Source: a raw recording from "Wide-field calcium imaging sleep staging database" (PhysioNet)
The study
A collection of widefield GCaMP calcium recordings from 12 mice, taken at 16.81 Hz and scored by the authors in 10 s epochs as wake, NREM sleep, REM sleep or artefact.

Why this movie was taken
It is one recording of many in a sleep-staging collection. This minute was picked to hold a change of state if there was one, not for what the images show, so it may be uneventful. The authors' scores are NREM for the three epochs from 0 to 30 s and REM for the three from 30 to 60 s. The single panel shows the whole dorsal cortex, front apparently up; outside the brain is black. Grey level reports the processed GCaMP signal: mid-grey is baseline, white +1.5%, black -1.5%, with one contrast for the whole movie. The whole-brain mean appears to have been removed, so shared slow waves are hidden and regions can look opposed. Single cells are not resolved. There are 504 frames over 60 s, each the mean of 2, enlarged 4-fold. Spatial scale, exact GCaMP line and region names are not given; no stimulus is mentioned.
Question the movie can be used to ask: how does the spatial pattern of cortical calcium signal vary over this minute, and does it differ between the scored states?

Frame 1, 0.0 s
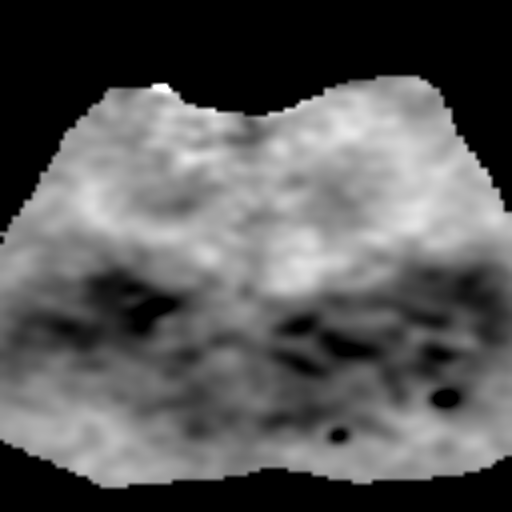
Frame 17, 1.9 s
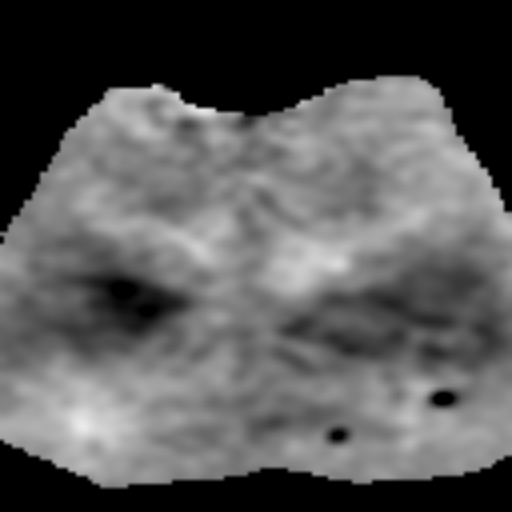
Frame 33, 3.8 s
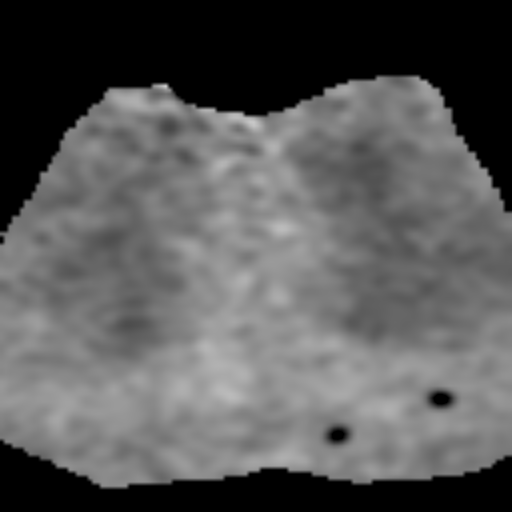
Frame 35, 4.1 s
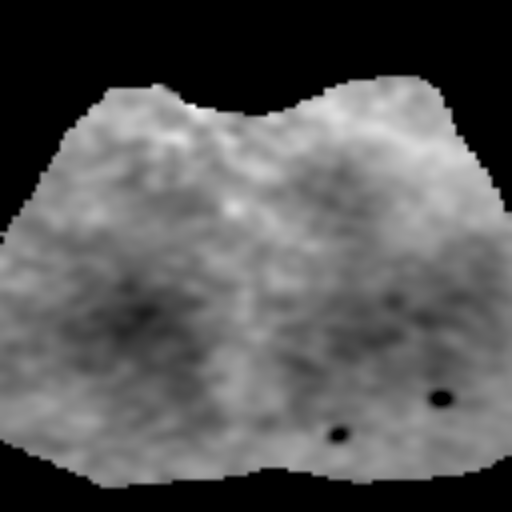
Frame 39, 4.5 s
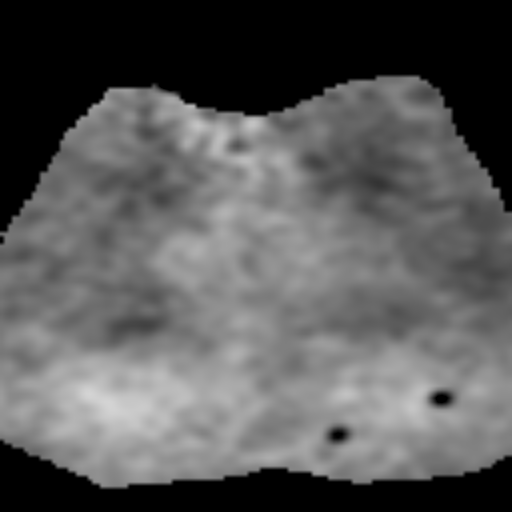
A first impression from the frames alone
The same fine branching outline appears dark, then bright, then bright again across states. The streaks at 0.0 to 1.7 s reappear dark at 22.2 s, and several of the same elements are bright at 27.3 and 59.9 s. The notes measured r = 0.94, -0.67 and -0.78. Changing firing alone is unlikely to redraw such a fine outline with either sign. Inference: fixed anatomy such as vessels with imperfect haemodynamic correction, or fixed local GCaMP gain, is driven by a signal that changes sign. This decides how much of the apparent state map is neuronal, and may offer an internal readout of blood change through sleep.

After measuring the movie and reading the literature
A fixed branching outline modulates the brain map
Part of the fine branching pattern in this mouse's brain activity movie is a fixed outline, probably blood vessels, that turns dark or bright as the surrounding broad signal falls or rises, so those lines should not be read as changing fine-scale activity.

What could not be tested comes first: there is no vessel image, haemoglobin, raw fluorescence, motion trace or GFP mouse, so the cause of the outline is inferred.

The outline itself is real. A template from the first two seconds returns dark at about 22 s, inverts at 27 s and again at 60 s (r 0.83, -0.57, -0.72; shifted templates at most 0.21). The two bright episodes resemble each other only moderately (0.37). Sign follows the surrounding broad signal rather than sleep state: it agrees in 265 of 295 frames here, and in 176 of 215 to 367 of 376 in three other recordings of this mouse. Bright lines occur in NREM at 27 s.

The main test used other recordings. The map of how strongly each pixel follows its surroundings is shared in 6 of 6 pairs of Ms4 recordings (r 0.72-0.89; shifted copies at most 0.34) and in NREM and REM separately. Scaled by the broad signal, the held-out map predicts the outline with the right sign in 4 of 4 episodes (r 0.67-0.86). Two other mice, one movie each, have their own stable map, unlike this one.

The account is partial. The map explains 20% of fine variance in this movie, while neighbouring frames share 54% and 36% stays repeatable but unexplained. An additive part exists. Slow and fast maps agree in this movie (0.67) but weakly in the other mice (0.34, 0.12).

The lines look like vessels, paired and converging on the midline, and are more line-like than 500 surrogates, which does not identify them. A photon-noise proxy failed in all three mice and carries no weight. Slow gain exceeds fast gain in 4 of 4 Ms4 recordings (0.90-1.10 against 0.17-0.52), with a small lag, suggesting residual blood absorption plus a smaller fast gain. The lag is shorter than the vascular lag reported in sleep. A blood readout is not demonstrated.

Processing matters. Haemodynamic correction, division by baseline and spatial smoothing before export could each create or shape such an outline. Removing a flat mean, averaging two frames, enlarging or excerpting cannot draw branches, but mean removal helps set the sign of the broad signal and so which episodes look dark or bright; a pixelwise regression could also imprint a fixed map.

The nearest opened paper, PMC5003860, reports vessel artefacts before and faintly after correction; PMC10592480 uses their removal as a quality check. The record says nothing and its paper was not found. This is a known kind of imaging artefact, measured here.

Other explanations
1. Fixed expression or neural-density gain without vessels. For: shared map across bands in fc9 (slow against fast r 0.67). Against: midline-converging branches, and gain two to five times higher when slow. Not tested with an expression map. 0.18.
2. Pure haemodynamic residual. For: strongest below 0.3 Hz in 4 of 4 Ms4 recordings, small lag. Against: a repeatable 1-4 Hz map (split-half 0.73, 0.53, 0.33, 0.58), near zero lag in fc9. In fc3 and fc4 the fast gain is only 0.17-0.19, so this rival fits those better. Breathing-linked pulsation not excluded. 0.2 as sole cause.
3. Brain motion moving vessel edges. For: would draw outlines. Against: sign tracks the local broad signal in 4 of 4 recordings. No motion trace exists here. 0.07.
4. Fine-scale neural patterning as the cause of the recurring outline. Against: same map in separate recordings and states. It remains open for the unexplained repeatable fine variance. 0.05.
5. Chance, clipping or display. Against: shifted-map nulls, 0.1% saturation. <0.02.

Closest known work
Nearest: PMC5003860 (opened in passages), wide-field GCaMP review. Same: strong vessel artefacts before haemodynamic correction, and its Fig. 7 caption says only minor vessel artefacts remain after; cross-talk is multiplicative. Differs: stimulus responses, no sleep, no sign-changing outline in the passages read. Left as new: only the measured fixed map in this dataset and its use across NREM and REM, a description of a known artefact.
PMC10592480 (passages): judges correction by removal of 'vessel-like artifacts'; imperfect near midline. Differs: jRGECO1a, awake.
PMC5648115 (passages): Washington University GCaMP6 imaging, one-wavelength ratiometric correction, global-signal regression, possible overcorrection. Differs: no sleep.
PMC7647397 (passages): simulated large vessels reduce fluorescence from tissue below.
PMC12119086 (passages): GFP changes without calcium, attributed to vessels.
PMC7758068 (passages): blood volume rises in NREM and more in REM; neural-to-vascular lag about 1.3-1.5 s.

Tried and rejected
Photon-noise vessel proxy: no match in 3 of 3 mice, uninformative.
Purely lagged account: whole-trace best lag 0 s in fc9 and fc8, 0.12 s in fc4, 0.83 s in fc3; rejected as sole cause for fc9, less firmly for fc3.
REM-specific outline: both signs occur within a state.
Exact mirror-image gain without offset: rejected.
My earlier statement that the unexplained variance is presumably noise: wrong, withdrawn.
Same-pixel transfer shares noise between fine and broad signals; contralateral estimate preferred.
Slow and fast maps agree less in other mice: 0.34 in Ms10, 0.12 in Ms5, so one common map at all speeds is not general.

